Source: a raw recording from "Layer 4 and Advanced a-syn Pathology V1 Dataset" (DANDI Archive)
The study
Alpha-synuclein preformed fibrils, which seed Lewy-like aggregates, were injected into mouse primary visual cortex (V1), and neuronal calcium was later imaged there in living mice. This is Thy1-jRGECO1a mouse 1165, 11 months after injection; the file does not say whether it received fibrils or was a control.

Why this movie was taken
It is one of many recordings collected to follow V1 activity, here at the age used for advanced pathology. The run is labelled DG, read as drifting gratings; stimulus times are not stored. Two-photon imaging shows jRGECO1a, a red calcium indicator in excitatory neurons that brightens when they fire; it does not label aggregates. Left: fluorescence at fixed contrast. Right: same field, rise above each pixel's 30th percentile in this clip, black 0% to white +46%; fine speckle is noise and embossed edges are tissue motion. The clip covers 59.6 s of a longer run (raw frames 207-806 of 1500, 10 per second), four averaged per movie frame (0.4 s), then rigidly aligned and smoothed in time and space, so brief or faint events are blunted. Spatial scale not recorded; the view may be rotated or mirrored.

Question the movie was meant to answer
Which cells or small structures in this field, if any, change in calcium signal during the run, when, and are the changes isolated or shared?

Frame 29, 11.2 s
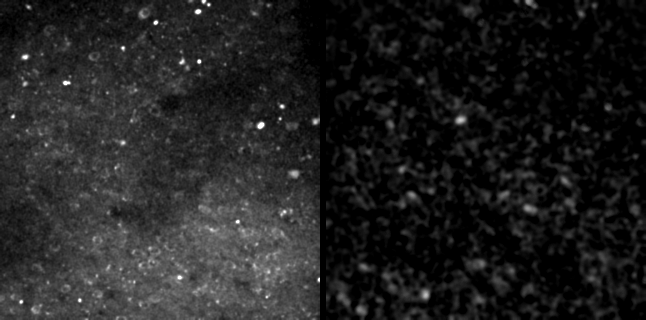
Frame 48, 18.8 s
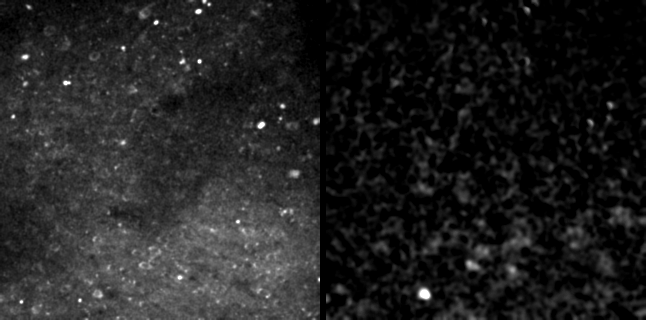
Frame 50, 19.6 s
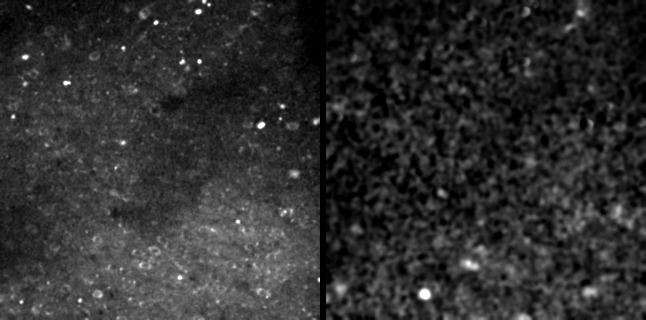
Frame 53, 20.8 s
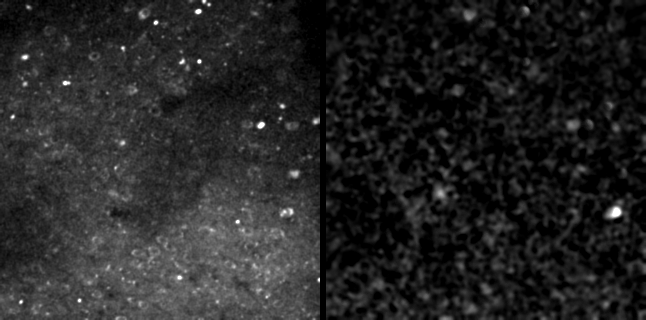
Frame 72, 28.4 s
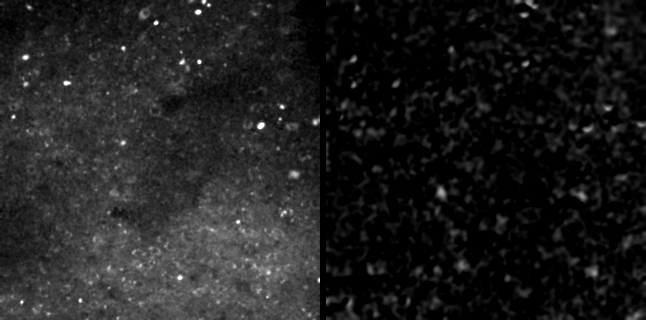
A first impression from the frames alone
Several cells appear to repeat their response pattern after 32 s, or eight 4 s cycles. The notes describe a 4 s beat but no longer repeat. The soma beside the paired puncta responds at 8.4, 20.4, 40.4 and 52.4 s. Its second pair of responses is the first pair shifted by 32 s. The well-lit site responds at about 24.4, 36.0 and 56.0 s, again with one 32 s repeat. The site beside the vessel shadow is up near 20.4 and 52 s. Two dim-corner sites also look raised at times about 32 s apart (about 20.4 and 52.4 s; about 23.6 and 56.0 s), with weaker evidence. Eight stimulus conditions in a fixed order, with each cell answering a subset, would produce this. The two clearest cells also share the same 12 s and 20 s spacing, as expected if each answers two conditions, such as opposite drift directions. That reading is a guess. It would mean stimulus identity can be partly recovered from a file without stimulus times. The clip holds less than two 32 s periods, and the intervals were found after the fact.

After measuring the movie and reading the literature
A few visual neurons repeat after 32 seconds
In a one-minute recording of mouse visual cortex without stimulus times, two of five named sites clearly repeat their response pattern after 32 seconds, as would happen if about eight 4-second stimuli recurred in a fixed order, but the clip is too short to prove it.

The tests that would decide this, the full 150 s run and a stimulus log, could not be run. What follows is from clips shorter than two rounds.

Neurons in mouse visual cortex often prefer some grating directions. If stimuli come in a fixed order, a tuned cell should fire in its own slots and repeat them each round. The first reader saw hints of a round of 32 s, eight 4 s steps.

Two of the five named sites do this clearly. The soma by the paired puncta responds at 8.4, 20.4, 40.4 and 52.4 s (r=0.87 at 32 s). The well-lit site responds at 24.4, 36.4 and 56.4 s (r=0.79) and rises near 4 s as predicted, though a field-wide brightening blurs that. The vessel-shadow site repeats in part; the dim-corner sites are marginal.

The 4 s step is firm: five of five grating runs carry it, peaking 0.4-0.8 s after a multiple of 4 s of run time, and the spontaneous run has almost none.

The 32 s round is likely only for mouse 1165. In this movie, 7 of 12 cycles most resemble a cycle eight steps away, 5 of 12 without the named cells, against about 1.3 by chance. In another field of the same mouse it is 9 of 12, and 15 of 60 sites repeat at this lag, against four or fewer at any other. A second mouse is mixed: high similarity, but 4 of 12 cycles (p=0.07) and a tie with 28 s. Two further mice give 0 of 12.

Several measurements speak against it. Counting paired events finds nothing here without the named cells. Removing the first component or a pre-stimulus baseline abolishes the effect here and weakens it in the second field. The spontaneous run has a broad 28-32 s bump, significant with windows moved off the grid (corrected p=0.0085), so slow brain states can imitate a round. Tissue motion does not repeat at 32 s. Smoothing over about a second cannot make a 32 s repeat, but a short excerpt can exaggerate one.

Seen: response times and the repeats. Untested: that gratings, tuning or a fixed order cause them. The guess of opposite directions gains no support; there is no excess at four slots, and slot maps differ between runs.

The nearest paper opened describes tuned Thy1-jRGECO1a cells under eight directions; a comparable study randomised the order. The record states no order and no source paper was found. What is new is practical and tentative: a partial schedule for two unlabelled runs. Nothing here bears on alpha-synuclein.

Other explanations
1. Non-repeating (random) order, with chance repeats and selection after the fact: about 18% for mouse 1165. For: named-cell intervals were picked by eye and the event test is null without them (0.78). Against: 9 of 12 cycles in an independent field.
2. Slow brain-state rhythm near 30 s: about 15%. For: the spontaneous run of the same field as rec_16238509 has a broad 28-32 s bump and reaches corrected p 0.0085 off grid; rec_16238561 peaks at 9 cycles with large swings. Against: spontaneous nearest-cycle count 3 of 12 (p=0.16); DG peak is at 32.0 s in both fields and weaker off grid; cells repeat in different slots after frame-mean removal.
3. Motion, focus, bleaching or processing: about 2%. Shift autocorrelation at 32 s is -0.08 (main) and -0.33 (rec_16238509); motion-correlated ROIs excluded. Four-frame averaging and 1-2-1 smoothing act over about 1 s and cannot create a 32 s repeat. Excerpting could exaggerate one, since a 59.6 s clip gives only 6-7 independent pairs; the 30th-percentile display was not used for the traces. Single plane, so no projection was involved in making the clip from raw frames.
4. Reader's guess that the two slots are opposite directions: untested and without support. A simple 45-degree sequence predicts excess at 4 slots; measured -0.17, -0.11, -0.17 in the three positive runs against a shuffle mean near -0.07 for lag 8, so no excess, and no strong deficit either. A non-sequential order is not excluded. The vessel-shadow site uses three slots. Slot maps do not match across runs (main vs rec_16238509 r=-0.03).

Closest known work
PMC6181368 (nearest; passages opened): Thy1-jRGECO1a mouse V1, gratings in 8 directions, subsets of cells tuned. Same reporter, area and kind of response. Differs: the stimulus is known and mice were anesthetised; order is not inferred from activity.
PMC6448874 (passages opened): two-photon mouse V1, 8 directions, 3 s gratings plus 5 s gaps, order randomised per repetition. Same kind of tuning; differs in that random order would not give a consistent 8-step repeat.
PMC8643497 (opened by word search only, no match for grating, orientation, visual stimulation or jRGECO): alpha-synuclein seeding and cortical circuits in vivo; same disease model family, no match on stimulus order.
Left as new: only a tentative, file-specific reading of the stimulus schedule of this archive.

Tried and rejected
- Full-run autocorrelation and comparison with a stimulus log: not possible (59.6 s clips, no log).
- Same-cell prediction across DG runs: main field does not match the others of mouse 1165 (image correlation about 0.05), while rec_16238509 and the spontaneous run share a field (0.96).
- Shared slot order across runs by 8 x 8 maps: no consistent match.
- Sparse-event count: no effect in main without named cells, 4 pairs, 0.78 x; 9 pairs each in rec_16238509 (1.8 x) and rec_16238505 (3.2 x).
- First-component removal and pre-stimulus baseline subtraction: abolish the main effect and weaken rec_16238509. Dropping the largest-energy cycle instead leaves both intact.
- Off-grid control: weaker in the three positive runs, but the spontaneous run becomes significant (corrected p 0.0085), so the spontaneous control is not clean.

